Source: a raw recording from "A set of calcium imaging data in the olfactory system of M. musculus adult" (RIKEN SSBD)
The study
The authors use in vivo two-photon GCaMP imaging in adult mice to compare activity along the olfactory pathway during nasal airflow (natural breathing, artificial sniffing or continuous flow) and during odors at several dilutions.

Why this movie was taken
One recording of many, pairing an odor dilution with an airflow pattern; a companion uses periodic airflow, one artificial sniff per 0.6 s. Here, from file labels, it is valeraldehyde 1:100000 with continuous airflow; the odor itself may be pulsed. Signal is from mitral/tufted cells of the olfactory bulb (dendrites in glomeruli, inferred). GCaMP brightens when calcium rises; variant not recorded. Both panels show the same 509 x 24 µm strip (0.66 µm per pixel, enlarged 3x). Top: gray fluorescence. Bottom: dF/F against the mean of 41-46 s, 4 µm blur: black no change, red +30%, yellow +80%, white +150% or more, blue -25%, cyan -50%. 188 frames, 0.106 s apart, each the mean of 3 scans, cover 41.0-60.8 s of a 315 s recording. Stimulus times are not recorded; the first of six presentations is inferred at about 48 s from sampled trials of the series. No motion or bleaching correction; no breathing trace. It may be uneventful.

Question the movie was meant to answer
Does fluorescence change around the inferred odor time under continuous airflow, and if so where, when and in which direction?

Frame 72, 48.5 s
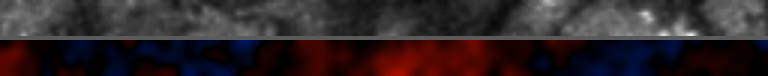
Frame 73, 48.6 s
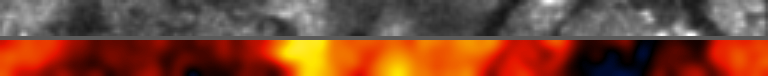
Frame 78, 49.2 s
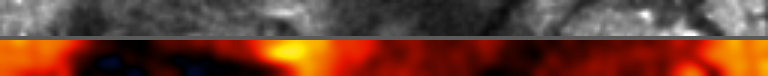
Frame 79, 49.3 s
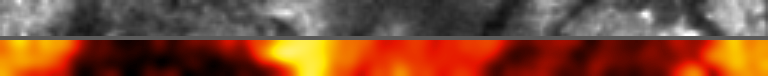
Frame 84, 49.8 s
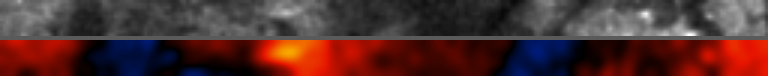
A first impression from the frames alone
Exactly two bursts about 0.62-0.65 s apart, then none, although airflow is nominally continuous. Seen: synchronous rises start at 48.5-48.6 s and 49.3 s, peak near 48.8 and 49.5 s in the same patches, and no third burst follows in 11 s. No rhythm of that period is evident beforehand. Inference: two odor pulses or a residual airflow modulation could pace them, but so could the circuit itself. One odor step could evoke a burst, recurrent or granule-cell inhibition and a rebound burst, with adaptation preventing a third. External tufted cells are known to burst intrinsically. A companion recording with similar spacing fits either a common delivery pattern or a common network time constant, so the pacemaker is unresolved.

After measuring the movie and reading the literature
Two odor responses, probably two odor puffs
In one recording made with nominally steady airflow through the nose, smell-processing tissue lit up twice about 0.6 s apart; a rhythmic-airflow recording of the same field did the same, so the odor probably arrived in two puffs, but no stimulus trace was available to prove it.

The cause cannot be tested here: there is no valve, odor-concentration or nasal-pressure trace, no single-pulse recording and no drug test. What can be tested is whether the two bursts are real, and they are, in one presentation in one movie.

Mitral and tufted cells carry odor signals out of the olfactory bulb. Under nominally steady nasal airflow, 48 of 63 unclipped strips of the field brighten twice, most often 0.64 s apart (37 of 48; sampling 0.106 s). The second burst has a median 86% of the first and almost the same map (r = 0.993). In five of seven patches the peaks lie near 48.84 and 49.46 s. The whole strip does not take part: the brightest patch gives one slow response. No third burst follows, although a small spot stays bright afterwards.

The data handling is unlikely to have made this. Averaging three scans blurs time to 0.106 s but cannot split one event by 0.6 s. The display blur and color scale were avoided by using the gray panel; clipped pixels were dropped. Motion is under 0.2 um and no frame repeats. The excerpt holds only one of six presentations, so a fixed doublet is not shown, and a single plane samples only this depth.

The companion, with one artificial sniff per 0.6 s, shows two odor bursts in 38 of 63 strips of the same field, and its airflow rhythm continues after they stop. It cannot decide alone, because two sniffs of one longer puff would look alike.

The best reading is that odor came in two puffs at the sniff interval (about 82%, inference). The match to the imposed period, the similar size and the same count support it. Several measurements do not: the companion's bursts begin about 0.1 s later, patch amplitudes differ, and a weak 1.68 Hz component precedes the odor here (1.3%, p = 0.007, against 23.5% in the companion). It is gone after 52 s. A weak airflow modulation or valve disturbance therefore stays possible (about 8%), as does a circuit echo (about 8%). The second burst is relatively smaller where the trough is deeper, which does not favor a rebound but is weak evidence.

The record gives no protocol. The likely paper, Iwata and colleagues 2017, could not be read; the file name suggests Figure 7 or S7. The nearest paper opened, PMC9145232, shows mouse mitral and tufted cells following odor pulses at constant airflow. Little is left as new: most likely the bulb simply followed its stimulus.

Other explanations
1. One odor step, then inhibition and circuit rebound (about 8%). For: intrinsic theta bursting of external tufted cells (title cited); undershoot shows suppression. Against: spacing equals the experimenter's period, no third cycle, no burst before the odor. Indirect test: a rebound might give a larger second burst where the trough is deeper; the opposite was seen (ratio rises with shallower trough, Spearman 0.53, p = 0.0001, 48 strips), though calcium summation also gives this, so it is weak evidence. 2. One odor pulse gated by residual rhythmic airflow or a valve disturbance (about 8%). For: the weak 1.68 Hz component before the odor. Against: roughly 1.3% against the companion's 23.5%, absent after 52 s, while troughs fall to 11-47% of peak in five patches; the brightest patch follows airflow at 24% in the companion but has no second burst here. A brief unrecorded valve disturbance is not excluded. Swapped labels are rejected by the same rhythm measurement. 3. Own breathing carrying odor (about 1-2%): no trace to test it; nasal flow is stated as artificial. 4. Imaging artefact (under 1%): see artefact checks.

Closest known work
Nearest opened: PMC9145232 (passages): mouse mitral/tufted cells follow 2-20 Hz odor pulses with airflow held about constant. Same: odor pulses pace these cells without matching airflow change. Different: electrophysiology, breathing mice, faster pulses. What is left as new: at most this slower doublet seen by calcium imaging under artificial airflow, a routine instance. PMC3027679 (passages): continuous deodorized nasal airflow evoked no slow respiration-related rhythm in rats; same near-flat baseline; different species, field potentials, no pulsed odor. PMC6597857 (passages): mitral/tufted inhalation responses can be multiphasic, which keeps the circuit rival open. PMC8578712 (passages): responses to successive artificial inhalations; cites external tufted bursting. PMC7378796 (passages): sniff-locking in GCaMP6f; cites Iwata 2017. Iwata 2017 not opened.

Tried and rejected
Clipping as the source of equal bursts: rejected, ratios and maps hold in unclipped pixels. Motion and repeated frames: rejected. Swapped labels: rejected. 'No residual rhythm at all': my own earlier reading, withdrawn; a weak 1.68 Hz component precedes the odor. Injecting 5% of the companion's rhythm gave a 2.5% fit against 1.3% without it, so only modulation above about 5% is ruled out. Delivery protocol: not found.

